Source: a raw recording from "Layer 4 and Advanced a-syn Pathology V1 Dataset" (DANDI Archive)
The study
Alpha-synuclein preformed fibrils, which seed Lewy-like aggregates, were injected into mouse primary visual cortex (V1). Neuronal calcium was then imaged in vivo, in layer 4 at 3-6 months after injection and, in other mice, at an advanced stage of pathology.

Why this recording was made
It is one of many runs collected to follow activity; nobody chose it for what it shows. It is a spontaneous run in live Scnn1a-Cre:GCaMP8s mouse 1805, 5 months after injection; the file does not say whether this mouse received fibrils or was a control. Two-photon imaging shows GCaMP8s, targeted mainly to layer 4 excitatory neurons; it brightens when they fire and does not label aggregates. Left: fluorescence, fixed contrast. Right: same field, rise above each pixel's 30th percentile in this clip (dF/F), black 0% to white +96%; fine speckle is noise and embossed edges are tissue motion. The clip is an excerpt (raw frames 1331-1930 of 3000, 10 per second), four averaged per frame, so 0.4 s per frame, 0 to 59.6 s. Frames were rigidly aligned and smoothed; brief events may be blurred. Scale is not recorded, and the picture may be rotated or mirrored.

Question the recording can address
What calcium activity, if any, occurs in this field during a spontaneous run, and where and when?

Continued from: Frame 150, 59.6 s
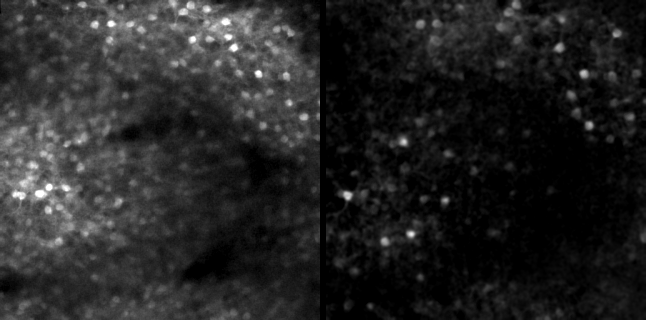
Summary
Layer 4 excitatory neurons integrate thalamic and local recurrent input while inhibition limits how many fire; spiking admits calcium, which brightens GCaMP8s. In this clip, small, changing sets of neurons were active throughout: typically about 5 of some 340 resolvable somata stood more than 30% above their surroundings in a frame, and never more than about 17 (18.8 s). Diffuse neuropil signal swung together across much of the field, peaking near 10, 18-19, 23, 26, 42 and 50 s and lowest near 1, 28-30, 49.6 and 53-54 s. A minority of somata brightened around these rises, in staggered order. Coherent neuropil fluctuation with weakly correlated cells is also known in layer 2/3 of mouse V1 (PMC5519560). Other volleys were local: low in the left-hand patch (4.0 and 46.0 s), in the upper patch (15.2-15.6 s) and in the upper left (36.0 s). The 15.2 s volley, sharply confined with resting cells in focus, is the best evidence for shared synaptic input; at 50.0-50.8 s neuropil rose on the left first and elsewhere later. Some neurons stayed raised for seconds, probably by repeated spiking, while others flared briefly. Fine processes lit beside some bursting somata, probably as calcium entered proximal dendrites. Movement in depth blurred the tissue most at 23.6-24.0, 26.8, 39.6 and 45-47 s, where cell changes are less secure.

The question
Largely answered for activity, not for its cause. Sparse, asynchronous somatic calcium activity clearly occurs during this spontaneous run, in both bright patches, the dim region between them and near the bottom and far edge. Compact bright somata at 0.0, 19.2, 34.8 and 59.6 s show the active set changing; 8.0 s shows a burst with its processes, 15.2 s a local volley, and 50.0-51.2 s recruitment and decline. Most neuropil rises occur while resting somata keep their contrast, so they are probably real; those at 26.0, 44.8 and 45.6 s, with dark cell-shaped holes, are less certain. The movie cannot give spike counts, separate spontaneous firing from behaviour-related drive, or link activity to alpha-synuclein, because treatment is unknown and aggregates are unlabelled. Steadily firing cells could also be hidden by the within-clip baseline.

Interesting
1. Adjacent neurons sometimes fire in turn (left-edge pair, 20.8-21.2 s; upper-patch pair, 50.0-51.2 s). This could reflect local excitation, competition through inhibition, or chance. Focus was stable at both handovers, but in the upper pair the later peaker was already active at 49.2 s, which weakens simple driving of one by the other. Confidence in an interaction is low. Test with shuffled-timing statistics over the full run, then holographic stimulation of one cell.

2. A few neurons stay active for seconds while neighbours change, such as the low dim-region cell (46.4-48.8 s) and the upper-patch soma (51.2-58.8 s). They could be more excitable, receive persistent input, or clear calcium slowly. In other work, fibril seeding raised spontaneous activity in layer 2/3 of somatosensory cortex (PMC8643497), but this mouse's treatment is unknown. Confidence that activity is prolonged is moderate; its cause is unknown. Test with targeted recordings during imaging, and compare known fibril and control mice with aggregates mapped afterward.

3. The neuropil switches between field-wide swings and volleys confined to one patch. Field-wide swings could follow arousal, and local ones clustered thalamic or recurrent input. Over this clip haze did not track focus loss or local tissue displacement beyond chance, although in another mouse's run it did, so movement or behaviour may matter there. Confidence that the local volleys are real is high, in their source low. Test with pupil and running records, a calcium-insensitive red marker and labelled thalamic axons.

